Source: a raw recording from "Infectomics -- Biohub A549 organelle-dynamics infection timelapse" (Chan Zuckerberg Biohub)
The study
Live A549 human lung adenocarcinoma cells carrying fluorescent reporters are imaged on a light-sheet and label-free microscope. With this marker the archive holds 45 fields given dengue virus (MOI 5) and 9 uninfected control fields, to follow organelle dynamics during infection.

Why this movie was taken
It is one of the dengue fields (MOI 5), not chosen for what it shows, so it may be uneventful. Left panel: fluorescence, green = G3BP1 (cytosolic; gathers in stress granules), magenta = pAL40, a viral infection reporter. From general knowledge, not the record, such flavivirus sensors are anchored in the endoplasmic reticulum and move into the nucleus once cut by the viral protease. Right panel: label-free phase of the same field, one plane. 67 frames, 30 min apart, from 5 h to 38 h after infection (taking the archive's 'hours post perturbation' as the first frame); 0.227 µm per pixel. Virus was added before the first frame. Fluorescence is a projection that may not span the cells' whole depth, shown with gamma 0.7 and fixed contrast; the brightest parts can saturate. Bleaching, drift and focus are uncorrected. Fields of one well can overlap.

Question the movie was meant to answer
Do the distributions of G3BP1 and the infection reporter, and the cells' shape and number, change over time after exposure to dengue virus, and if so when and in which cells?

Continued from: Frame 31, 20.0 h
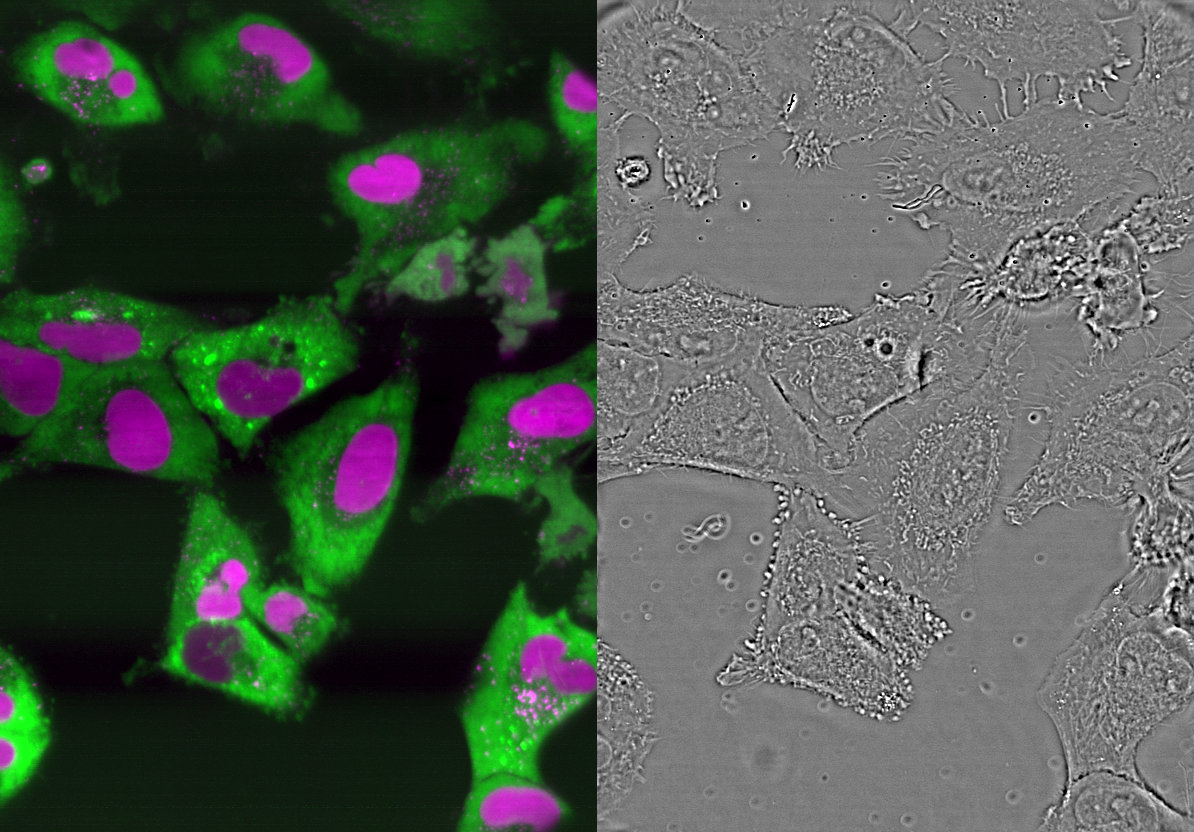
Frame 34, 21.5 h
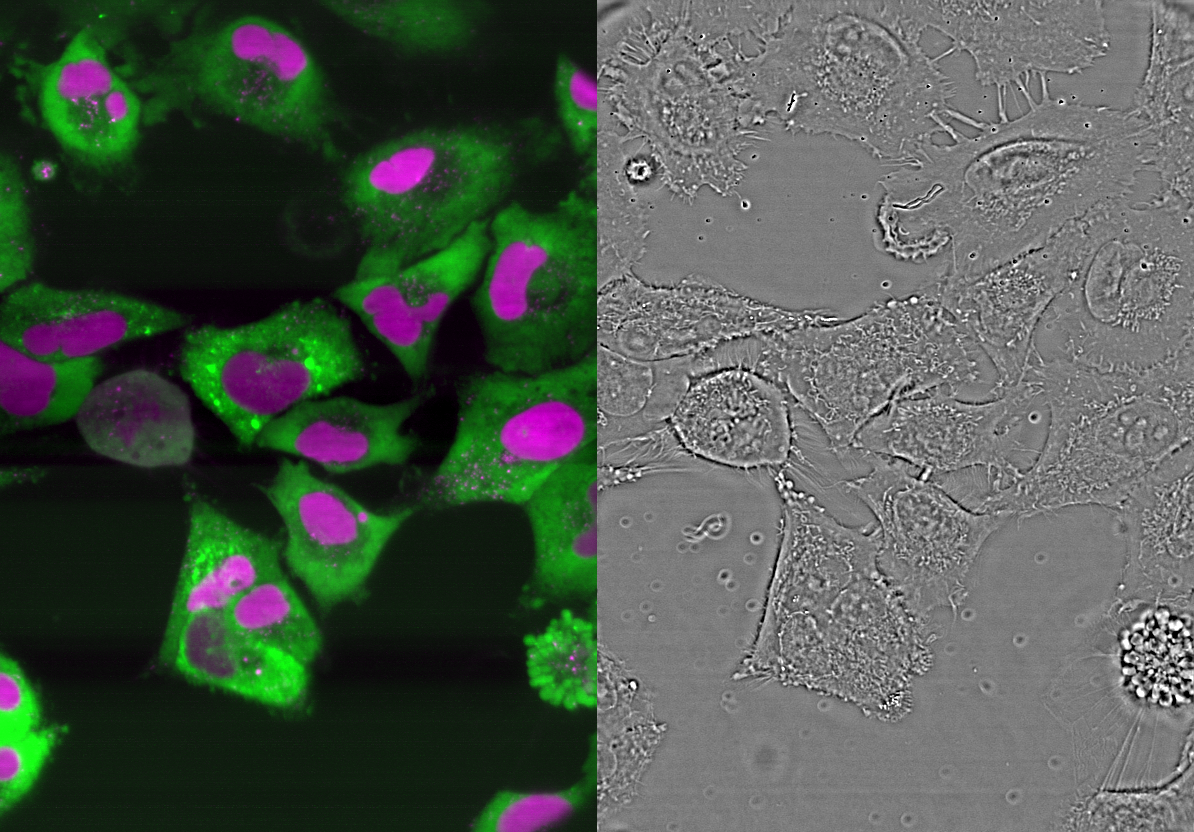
Cell fates now diverge. The puncta-rich cell across the gap is probably dying: it is still spread at 21.0 h, but by 21.5 h a detached-looking ball of blebs with scattered pAL40 puncta occupies its place, tethered by retraction fibres, with no distinct pAL40-filled nucleus. Such rapid collapse with all-round blebbing fits apoptosis, although another rounded body at the field edge at 21.0 h leaves its identity slightly uncertain, and one cell cannot show the virus caused it.

Other pAL40-positive cells keep cycling. The elongated cell rounds up and loses its nuclear boundary by 20.5 h, is in cytokinesis at 21.0 h, and yields two spread daughters with pAL40-filled nuclei by 21.5 h. One has a small satellite body, possibly a micronucleus. The lower left island cell then enters mitosis.

The wedged cell's G3BP1 granules persist after its vacuoles vanish by 21.0 h, so they are sustained. Similar bodies cluster beside the nucleus of the lobed daughter from about 20.5 h, probably a further stress-granule response, though their crowding on one side of the nucleus leaves a vesicle cluster possible.

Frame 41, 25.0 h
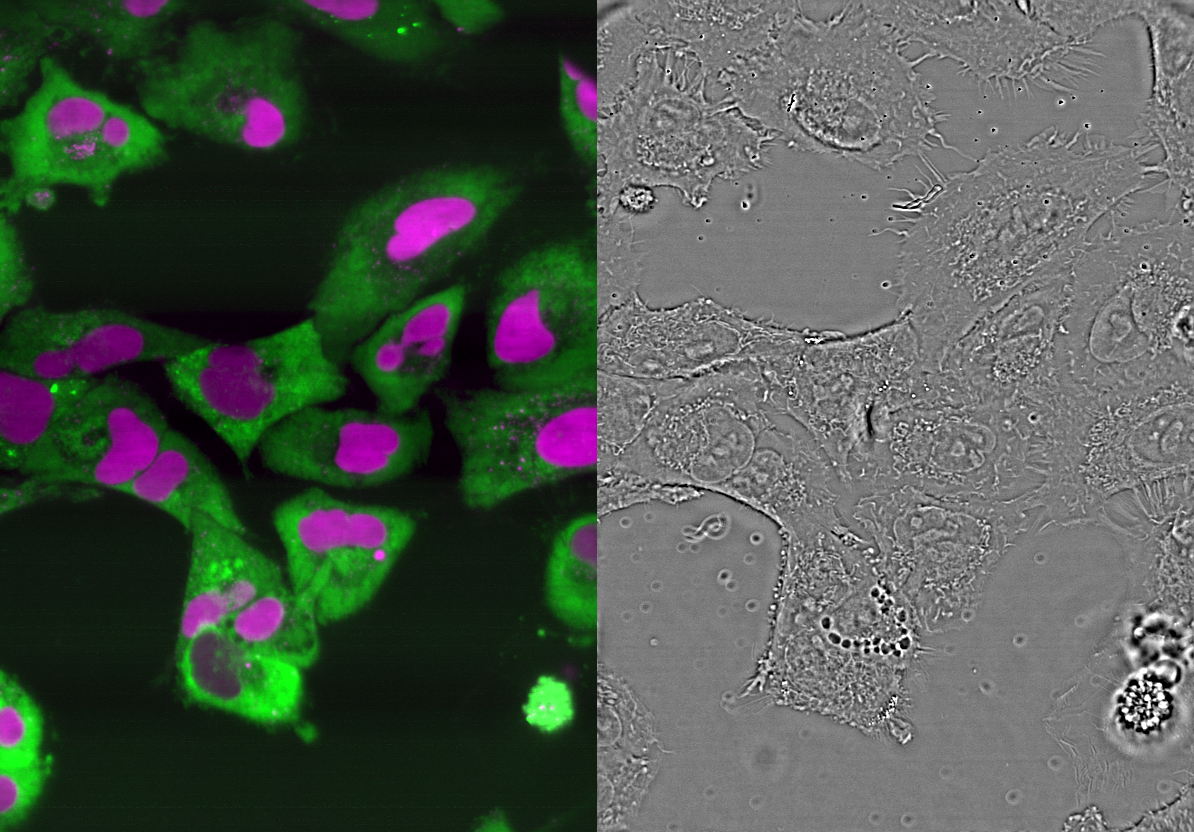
The granule response in the wedged cell proves reversible. Its large G3BP1 granules persist through 22.5 h, shrink and become fewer from 23.0 h, and are almost gone by 25.0 h, while G3BP1 is again mostly diffuse and the cell stays spread. This fits stress granules dissolving as translation initiation recovers, although focus could contribute. Its nuclear pAL40 stays comparatively weak. The lobed daughter keeps perinuclear granules, and new spots appear by 25.0 h in an island-left cell, so the responses are asynchronous.

Strongly positive cells still divide. The lower left island cell is two-lobed at 22.0 h and two separate cells with pAL40-filled nuclei by 22.5 h; by 24.0-25.0 h the daughters have crept together and their nuclei abut, which fits overlapping sisters. Another pAL40-positive cell at the field's lower edge is mitotic at 22.0 h and furrowing at 22.5 h.

The blebbed cell compacts, its G3BP1 signal intensifies, and smooth pAL40-filled spheres lie against it from about 23.0 h, perhaps nuclear fragments or swollen blebs, supporting death. A second blebbing mass at the field edge joins it from about 23.0 h. Round vesicles appear between the re-spread cell and its neighbour at 24.5 h, possibly macropinosomes again.

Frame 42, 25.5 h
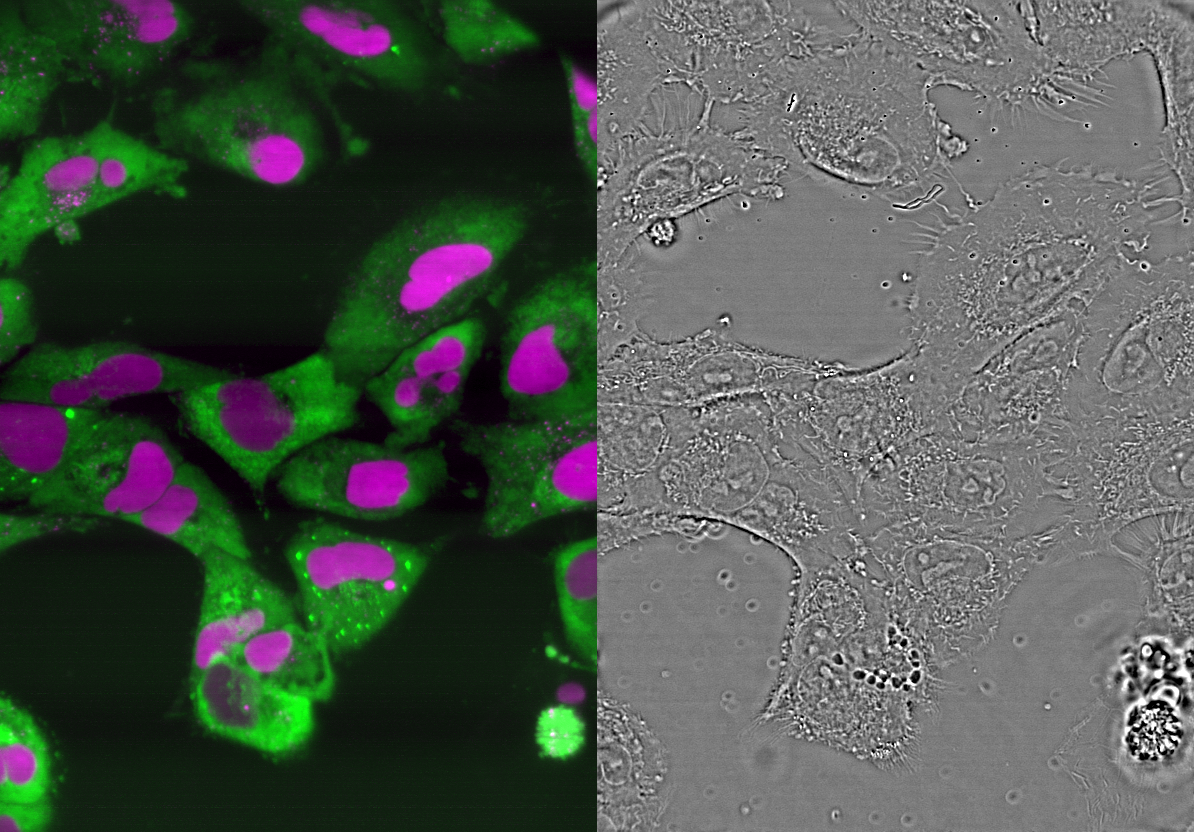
The cell carrying the pAL40-filled satellite body, probably one of the elongated cell's daughters, abruptly condenses its G3BP1 into many granules. Its cytosol is almost smooth at 25.0 h; by 25.5 h bright spots lie throughout it, with the largest near the edges and no matching pAL40. A field-wide focus change is unlikely because adjacent cells stay diffuse. In other work, stress granules assemble within tens of minutes once translation initiation is blocked, so this is probably a sudden block in one cell, perhaps through viral RNA sensing.

Its nuclear pAL40 is strong, so apparent protease activity does not prevent granules, yet the equally positive central cell above it has none. The cell remains spread, without signs of death.

The lobed daughter's perinuclear granules become smaller and fainter, suggesting partial dissolution, while the wedged cell's G3BP1 stays mostly diffuse, supporting recovery. The round vesicles persist beside the re-spread cell, whose nucleus is still dim.

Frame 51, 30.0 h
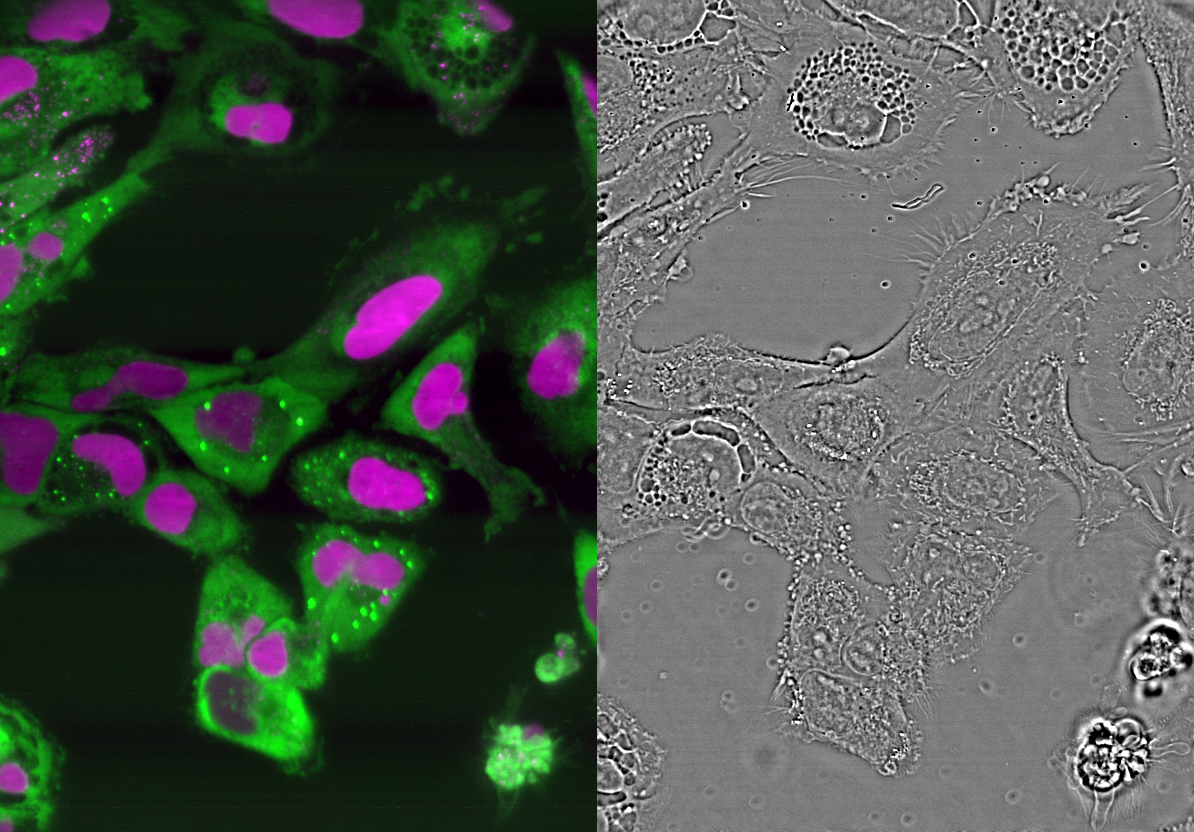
Translation blocks now probably strike several cells in quick succession, including one for the second time. The wedged cell, which had dissolved its G3BP1 granules, is still diffuse at 28.0 h, when it holds a large vacuole; by 28.5 h fine granules appear, and by 30.0 h they are fewer and larger, as fusing condensates would be. This recurrence fits reversible, possibly cycling stress granules. The central cell, granule-free until 28.0 h, fills with granules by 28.5 h, as does an upper-left cell, and the lobed daughter's sister gains large ones at 28.0-29.0 h. The satellite-body cell keeps its granules, now coarser. The first cell at the island's left to form granules is by contrast smooth again.

Upper cells, meanwhile, become packed with rounded, G3BP1-excluding vacuoles from about 28.0 h. One of the lower-left daughters, now clearly apart from its sister, develops vacuoles by 28.5-29.0 h and fine granules at 29.0 h. The vacuoles could be swollen ER or endosomes, or macropinosomes; viral causation is unproven. Vacuoles and granules coincide in that daughter, but the central cell has granules without obvious vacuolation and the upper cells the reverse, so the two responses can separate.

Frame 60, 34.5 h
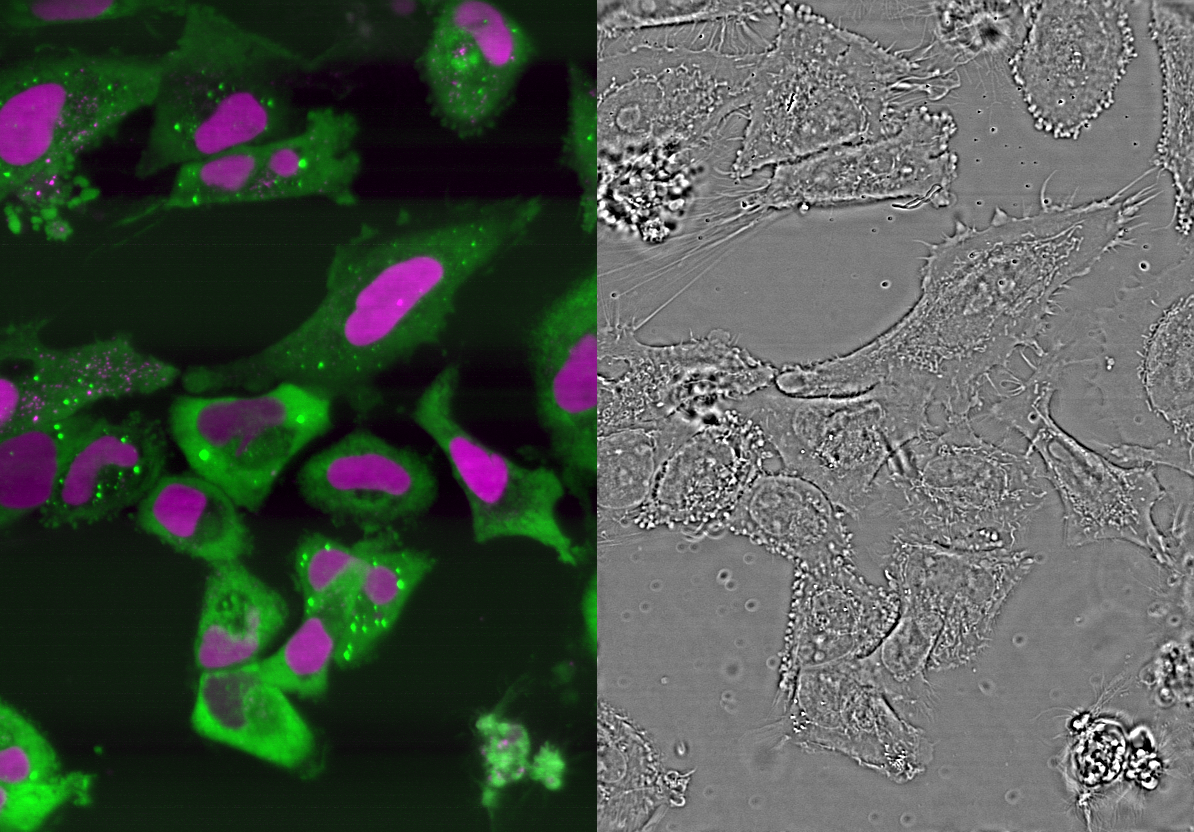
Cell loss now accompanies reversible stress responses. The upper cell at the island's left, above the wedged cell, collapses within one interval: it is spread at 30.0 h and a blebbed ball by 30.5 h. This cell formed granules at 17.0 h but had lost them before it died, so granules need not be present at collapse. The blebbed mass persists through 34.5 h while a puncta-rich neighbour spreads beneath or around it, so this is probably death. Its nuclear pAL40 was comparatively weak, so reporter intensity does not predict collapse. Another puncta-rich cell at upper left blebs abruptly between 34.0 and 34.5 h, though its outcome is unknown.

Vacuolation proves transient: the upper cell clears by 31.0 h, while the large bright-nucleus cell fills by 31.0 h and clears by 34.0 h. This fits macropinosomes or reversible swelling better than terminal damage.

Translation arrest probably eases in the central cell, whose G3BP1 granules fade by about 34.0 h. The wedged cell keeps fewer, larger granules, and the satellite-body cell stays granular. The upper cell gains granules from 32.5 h, and the bright-nucleus cell its first small ones at 34.5 h. Both condense G3BP1 only after their vacuoles clear, so the two responses can follow one another.

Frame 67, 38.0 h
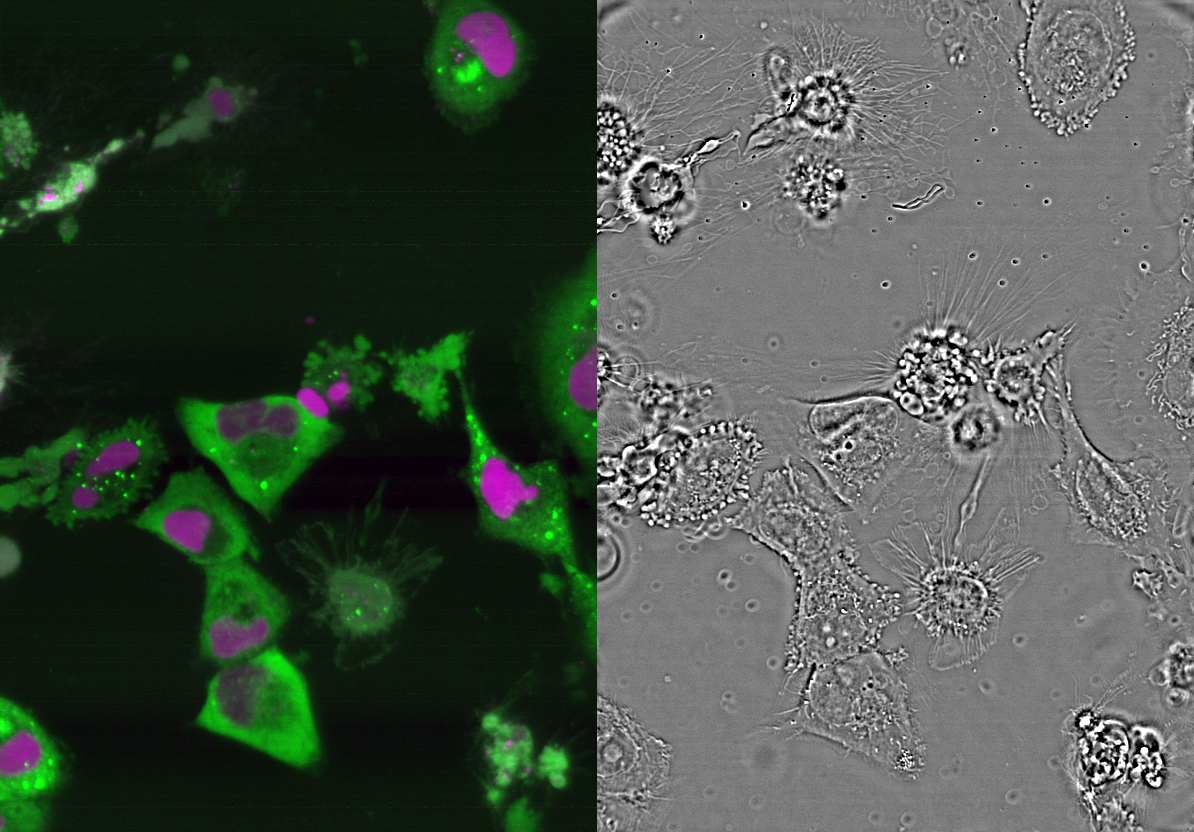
Cell death becomes widespread, and each collapse is abrupt. The granule-bearing upper cell with two pAL40-filled bodies is spread at 35.0 h, a blebbed ball by 35.5 h and a faint ghost by 36.0 h. The central cell, granule-free since 34.0 h, is spread at 35.0 h, shrinking at 35.5 h and a raised ball by 36.0 h. Its upper-left neighbours follow: one is gone by 37.0 h, and the upper cell beside it shrivels by 38.0 h. The large bright-nucleus cell accumulates G3BP1 granules from 35.5 h but stays spread until 37.5 h; by 38.0 h a blebbed mass with compact pAL40 bodies occupies its place, which fits apoptotic nuclear fragmentation. The lobed daughter's sister crawls up beside the dead central cell, shrinks, and is probably the second blebbed body there.

The satellite-body cell rounds up on retraction fibres and loses its nuclear pAL40 boundary. Mitotic cells dim similarly on rounding, so leakage is not certain, but its pAL40 already falls at 37.5 h while it is spread and granular, which favours injury. The upper-left cell that blebbed earlier shrivels, so it has probably died.

The wedged and re-spread cells, with weak nuclear pAL40, remain spread. Heavier infection may favour death, although some strongly positive cells survive. Granules precede several collapses, yet the wedged cell keeps a few and lives. Two uninfected fields stay covered with spread cells to 38 h, which makes a viral cause likely.

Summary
Dengue-exposed A549 cells pass from probable viral protease activity, through intermittent stress responses, to death, each on its own schedule. At 5 h pAL40 sits in perinuclear puncta and nuclei are dim. From about 7.0 h it fills one nucleus, by 10.5 h several more, and by 16.0 h most, as expected if the viral protease frees it from the ER for nuclear import. The cells nevertheless keep dividing, and one strongly positive cell completes mitosis between 18.5 and 20.0 h.

G3BP1 condenses into probable stress granules in one cell after another: first in the dim re-spread cell (about 11.0 to 16.0 h), then briefly in a top cell (16.0-16.5 h) and in an island-left cell from 17.0 h. The granules dissolve and return in the wedged cell (19.5, 25.0, 28.5 h) and strike several cells around 28.5 h. Vacuoles fill and clear in some cells. After scattered losses from 21.5 h, abrupt blebbing and collapse become widespread between 35.5 and 38.0 h, while several weakly positive cells remain spread.

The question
The movie answers much of it: both distributions, cell shape and number change. pAL40 becomes nuclear in most cells from 7.0 to 16.0 h (compare 5.0, 10.5 and 20.0 h); the re-spread cell stays dimmest. G3BP1 becomes granular in a changing minority from about 11.0 h (13.5, 20.0, 25.5, 28.5 h), not in proportion to nuclear pAL40. Division and migration offset early losses; the area covered by cells is steady at about 44% to 33 h, then falls to 27% by 38.0 h.

Two uninfected fields of one other well of the experiment show the same early puncta, but their nuclei stay dim, G3BP1 stays free of comparable granules in the times examined, and cell cover is maintained or rises to 38 h. A second dengue well shows the same nuclear filling, granules and later blebbing. The nuclear signal, granules and death are therefore probably virus-linked, but which cells are infected, and whether the granules are true stress granules, needs a second infection marker and a second granule marker. Cells entering or leaving the field also limit counting.

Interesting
1. Granules cycle in the wedged cell, and appear earliest in the re-spread cell, while nuclear pAL40 is weak or near baseline. Low viral load, or signals from infected neighbours, may provoke granules that heavier infection suppresses: dengue-infected Huh7 cells form almost none and repress translation without eIF2α phosphorylation [PMC5225315]. High G3BP1 could also lower the threshold in the re-spread cell. The recurrence is fairly secure, the mechanism a guess. Test with a second granule marker, viral RNA imaging and a PKR knockout or ISRIB.

2. Cells with apparent protease activity divide, and some progeny have lobed nuclei or satellite bodies. Infection could impair chromosome segregation, but similar nuclei existed at 5 h and in uninfected fields, and mitotic mixing can place reporter in nuclei. Division is certain, a viral effect weakly supported. Test with a histone marker, comparing segregation errors in infected and control cells.

3. Several cells collapse within a frame or two after spells of granules, yet the wedged cell survives, and two cells died after their granules had dissolved: the central cell by about 1.5 h, the island-left cell at least 1.5 h. Prolonged translation arrest may deplete short-lived survival proteins such as MCL-1, or recovery itself may release a death programme. The sequence is moderately supported, causation uncertain. Test with a live caspase-3 reporter, caspase inhibition and G3BP1/2 knockout, relating granule duration to death alongside uninfected controls.

